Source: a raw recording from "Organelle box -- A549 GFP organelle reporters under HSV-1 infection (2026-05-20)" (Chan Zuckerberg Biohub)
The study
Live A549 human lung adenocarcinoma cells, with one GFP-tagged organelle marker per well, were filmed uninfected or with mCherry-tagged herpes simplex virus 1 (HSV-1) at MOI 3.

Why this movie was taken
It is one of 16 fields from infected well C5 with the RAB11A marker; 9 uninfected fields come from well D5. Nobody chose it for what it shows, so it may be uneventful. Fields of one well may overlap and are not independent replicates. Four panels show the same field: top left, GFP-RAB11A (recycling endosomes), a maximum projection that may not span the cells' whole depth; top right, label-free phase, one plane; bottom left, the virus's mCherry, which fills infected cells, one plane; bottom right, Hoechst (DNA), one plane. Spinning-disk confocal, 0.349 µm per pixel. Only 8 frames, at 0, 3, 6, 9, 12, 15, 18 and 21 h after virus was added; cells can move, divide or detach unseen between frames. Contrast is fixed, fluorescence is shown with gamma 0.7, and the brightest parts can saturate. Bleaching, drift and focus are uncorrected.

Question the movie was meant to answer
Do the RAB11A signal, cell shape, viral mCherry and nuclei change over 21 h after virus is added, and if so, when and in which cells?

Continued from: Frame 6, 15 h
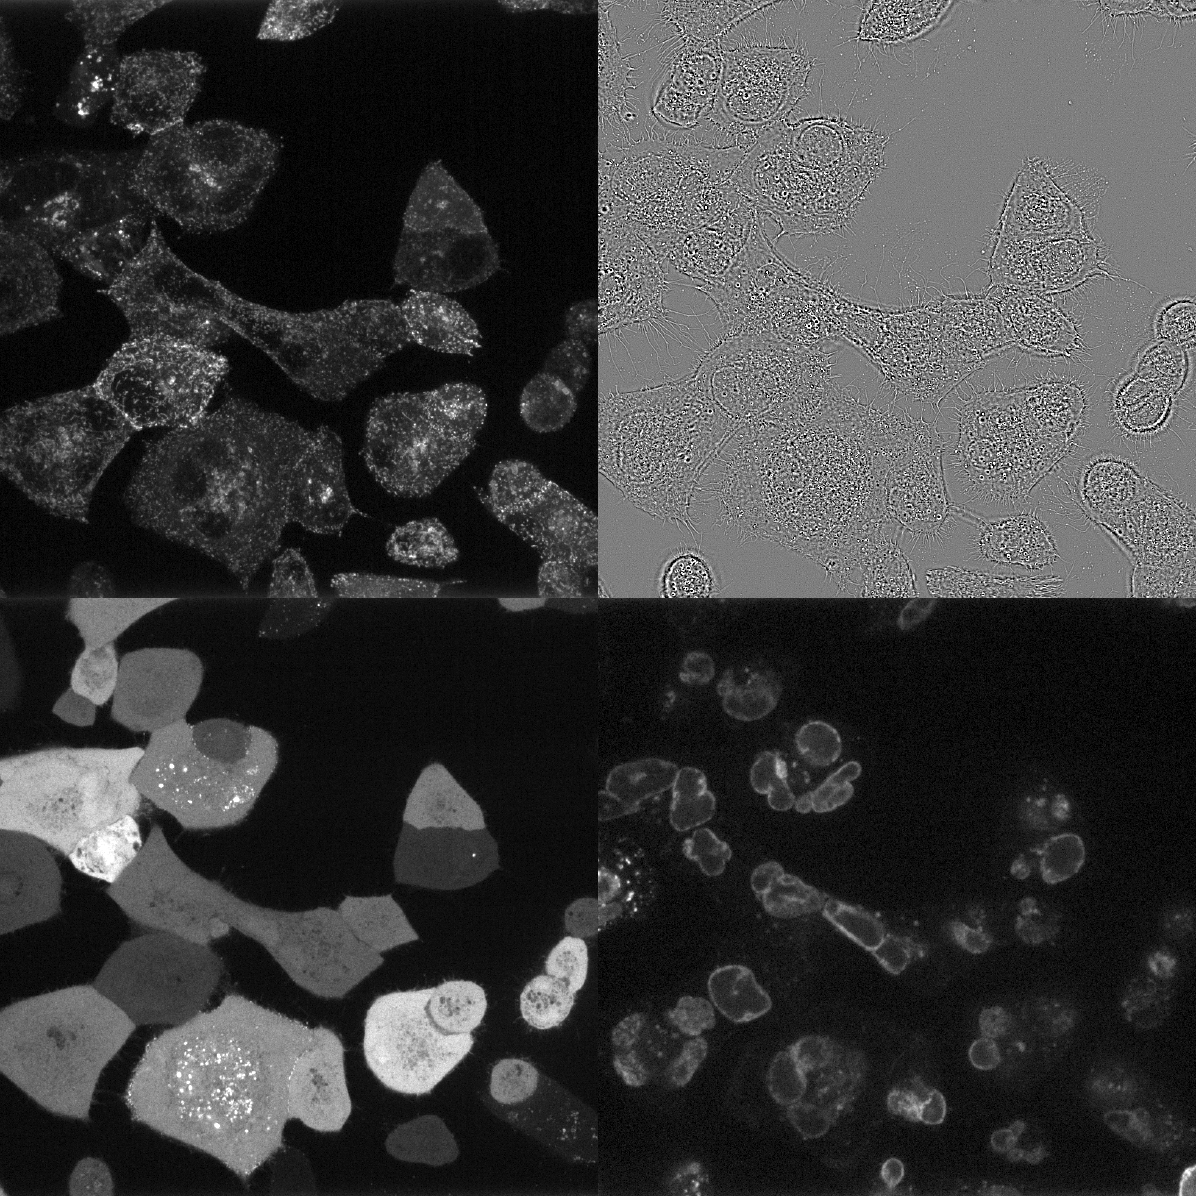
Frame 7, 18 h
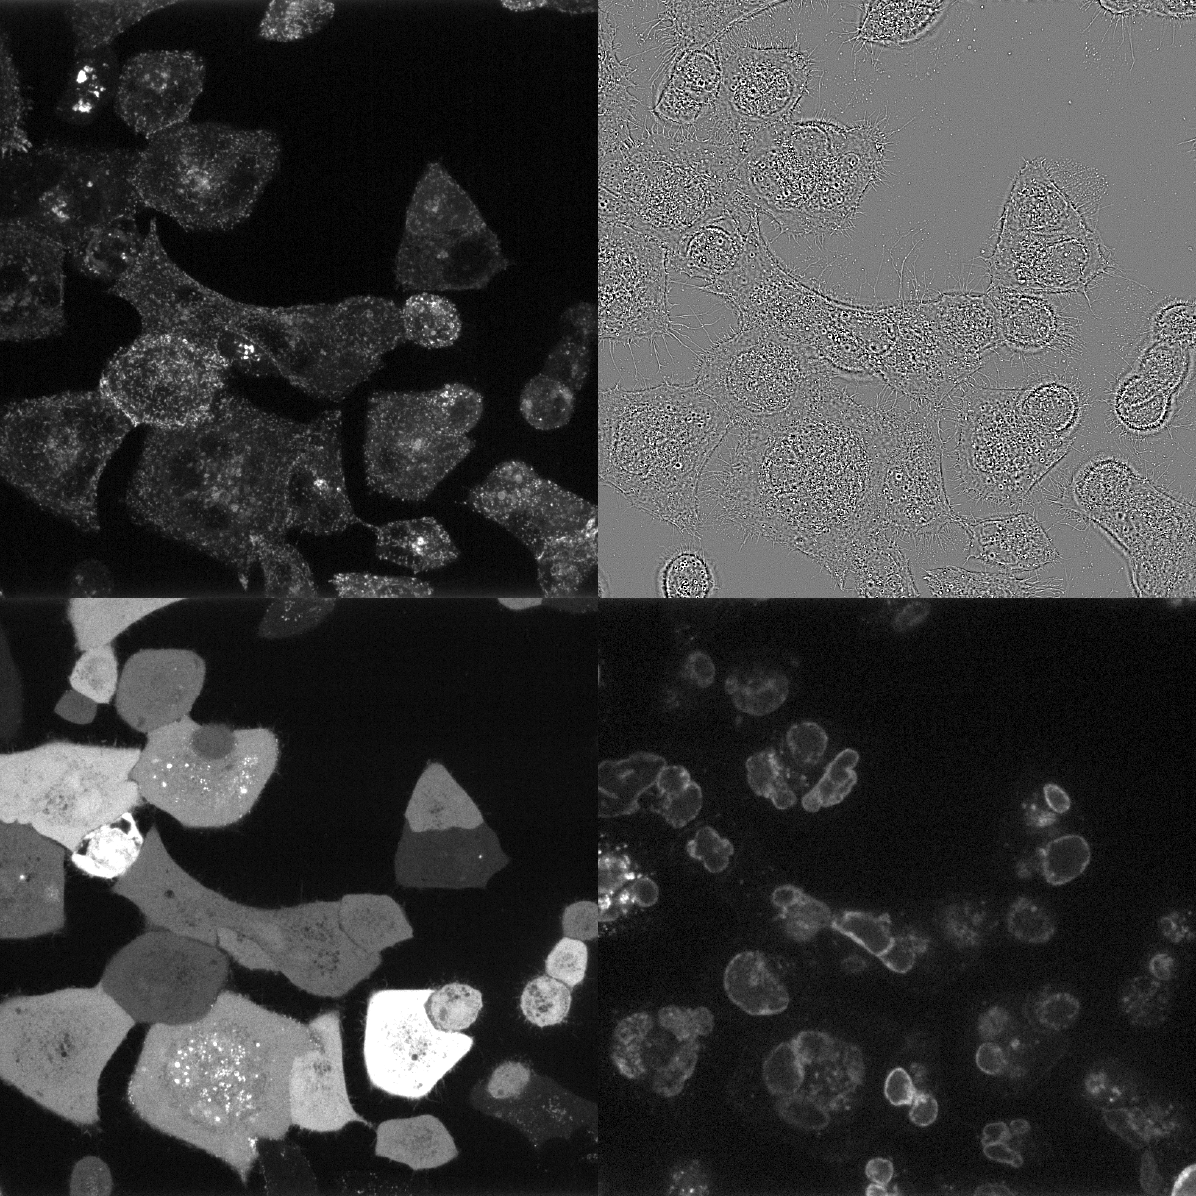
Viral expression keeps rising unevenly, and fresh intensity steps show that many touching cells remain separate. The bright cell below the joined body's far end has become angular and reached display saturation, yet its rounded companion stays dimmer and full of holes. The cell that had rounded against the large multinucleate one has stretched out and is now clearly brighter than it. The left-edge cell and the small isolated cell have also clearly brightened. The nub on the joined body's lower margin has spread into a brighter, sharply bounded sliver with its own small nucleus, so it is a neighbouring cell rather than part of the fused cytoplasm.

RAB11A still gathers in no common place. It forms bright clumps in the sliver and in the respreading small cell, whereas the brightest cell's peripheral puncta have dimmed and thinned. Overall the marker keeps fading in this field while uninfected cells under the same imaging hold nearly steady, so bleaching is an unlikely main cause; host shutoff or altered trafficking could explain it. Beyond the joined body's far end, a RAB11A-rich cell has rounded while still mCherry-dark, so rounding does not require detectable reporter.

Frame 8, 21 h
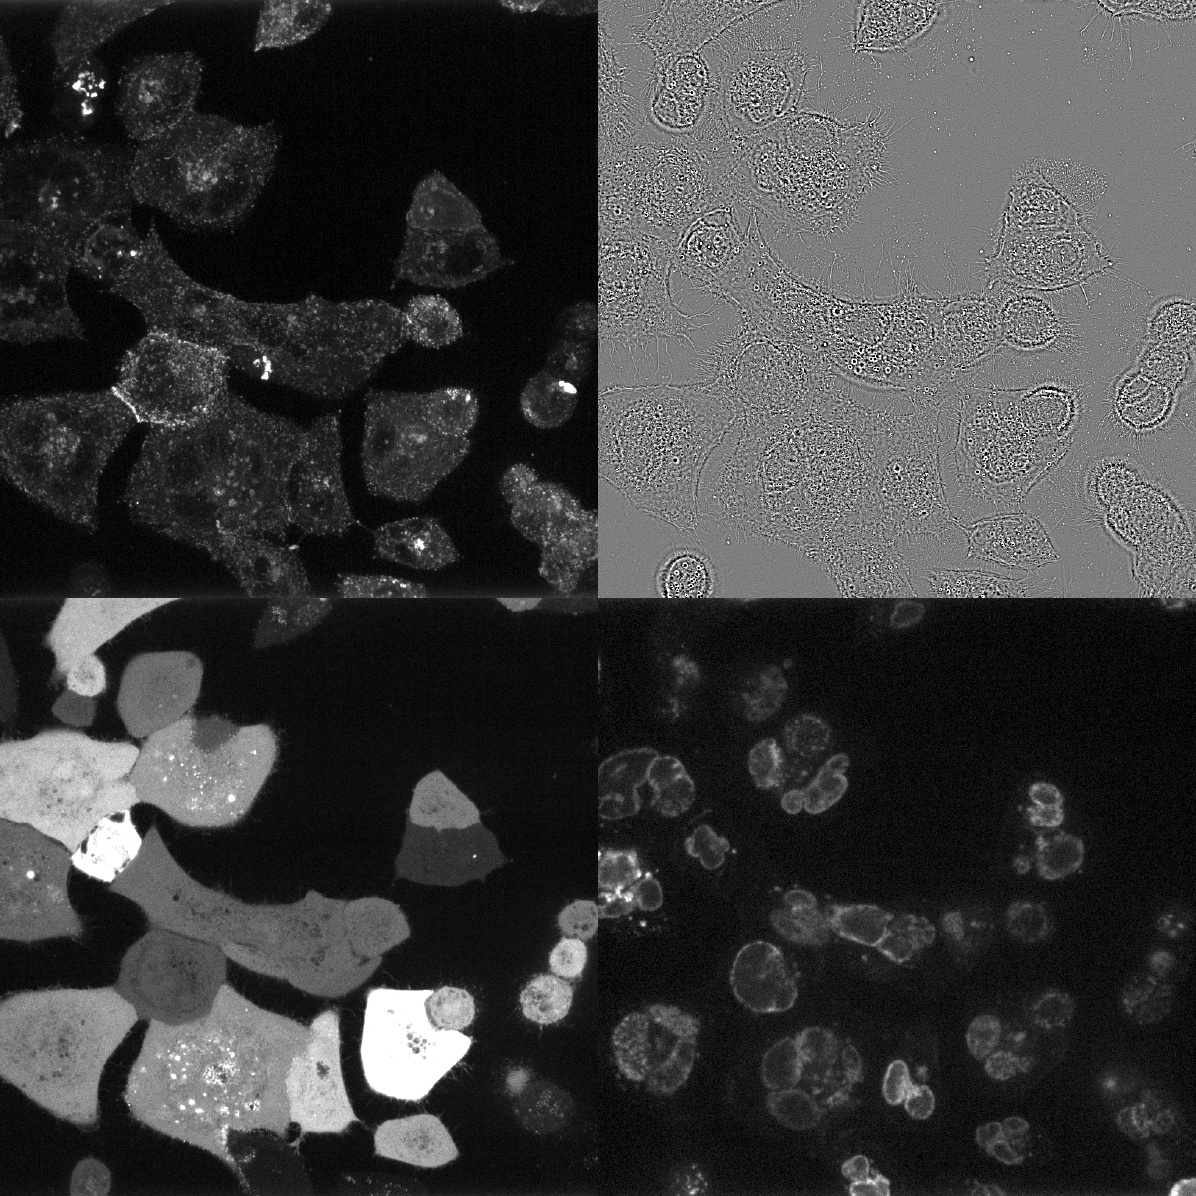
The infection is now advancing more through internal damage than through reporter gain: most mCherry levels have changed little since 18 h. The small isolated cell is an exception and is still brightening strongly, while the saturated cell cannot be judged. mCherry-excluding holes beside the nuclei have become coarser in that angular cell and in the stretched cell beside the large one, and a new cluster has opened among the puncta of the large multinucleate cell. Swelling of endosomes or Golgi membranes is likely, but the holes are not clearly RAB11A-rimmed.

The sliver along the joined body keeps a brighter, sharply edged upper part and blends with the body only at its lower tip, so it still looks mostly separate; thinning there could hide the border. Its RAB11A clump has become more compact and remains local. The polygon's dim patch keeps its sharp border, supporting a separate cell.

RAB11A shifts most in the dim, late-expressing cell above the large one: interior signal falls while it holds or brightens along the borders, perhaps from delivery to contacts or stalled recycling. The same cell's nucleus has swollen and rounded. Elsewhere RAB11A remains punctate or clustered and continues to dim. The cell at the lower right edge has contracted further, and its small positive companion has shrunk to a blurred remnant.

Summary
HSV-1 uses the A549 nucleus for gene expression and genome replication and host membranes for assembly; RAB11A endosomes normally recycle membrane to the surface. At 0 h the cells form a flat sheet with dispersed RAB11A puncta, some clustered beside nuclei. By 3 h they contract before mCherry is detectable, and by 6 h the sheet has broken into islands while roughly eight or nine cells express reporter. Cell cover falls from about 79% to 47% of the field by 9 h, whereas uninfected sheets close their gaps. Expression spreads and intensifies from 9 to 15 h, with most cells positive by 12 h. Some cells respread into broad, multinucleate bodies, probably by fusion, whereas sharp mCherry steps show that many touching neighbours stay separate. From 9 h, more nuclei show a Hoechst rim around a dim interior, as described when viral replication compartments displace chromatin [PMC6832731]. Faint mCherry puncta appear by 9 h and brighten by 12 h, and juxtanuclear holes are clear from 15 h. By 21 h most reporter levels are changing little, while internal damage continues.

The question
Largely yes. Cell shape changes first and broadly (3–6 h); a few cells respread from 9 h, but total cover stays near half. mCherry appears between 3 and 6 h, asynchronously, and reaches most cells by 12 h. Hoechst rims are tentative at 6 h and reach nearly half of measurable nuclei by 15–21 h, against under a tenth in uninfected fields, although lobed nuclei were present in both. RAB11A has no single redistribution: it gathers among nuclei in the large cell (9–12 h), stays scattered in the joined body, and becomes relatively stronger along borders in one late cell (21 h). It does fade, by about a third per cell area over 21 h and mostly after 12 h; three uninfected fields imaged the same way lose 6–17%, so bleaching explains little of it. The same contraction, rims and fading occur in two other infected fields. Uninfected cells instead spread and divide, so these changes go with the infected well, though all infected fields share that one well. The cause of RAB11A fading is not shown, and 3 h gaps hide fusion and cell exchange.

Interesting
1. Early reporter onset does not predict final level. In the pair beside the open gap, the lower cell is positive at 6 h while the upper is dark; by 12 h the upper is brighter, and by 15–21 h roughly three- to fourfold so, while the lower has levelled off. The lower cell may restrict infection or may have received fewer genomes. I am fairly confident, because a small satellite nucleus marks the lower cell throughout, so a swap is unlikely. Dense tracking with genome and viral-protein staining would test the cause.

2. A cell's nucleus gains a chromatin rim by 12 h, when its reporter is barely detectable, then enlarges from about 290 to 470 µm² in section and rounds by 21 h as reporter rises. Nuclear remodelling may begin at low reporter levels; nuclear swelling is known in HSV-1 infection of other cells [PMC6832731]. I am fairly confident of the shape change, less of its cause, given one focal plane. ICP8 staining and z-stacks, with a viral polymerase inhibitor, would test it.

3. Juxtanuclear holes multiply from 12 to 21 h and lie in RAB11A-rich zones in several cells, suggesting swollen endosomes or Golgi membranes. HSV-1 is reported to take its envelope from recycling endocytic membranes [PMC8262985], but these holes are far larger than virions. The holes are clear, their identity is not. High-resolution z-stacks with endosome and Golgi markers, or correlative electron microscopy, could identify them.

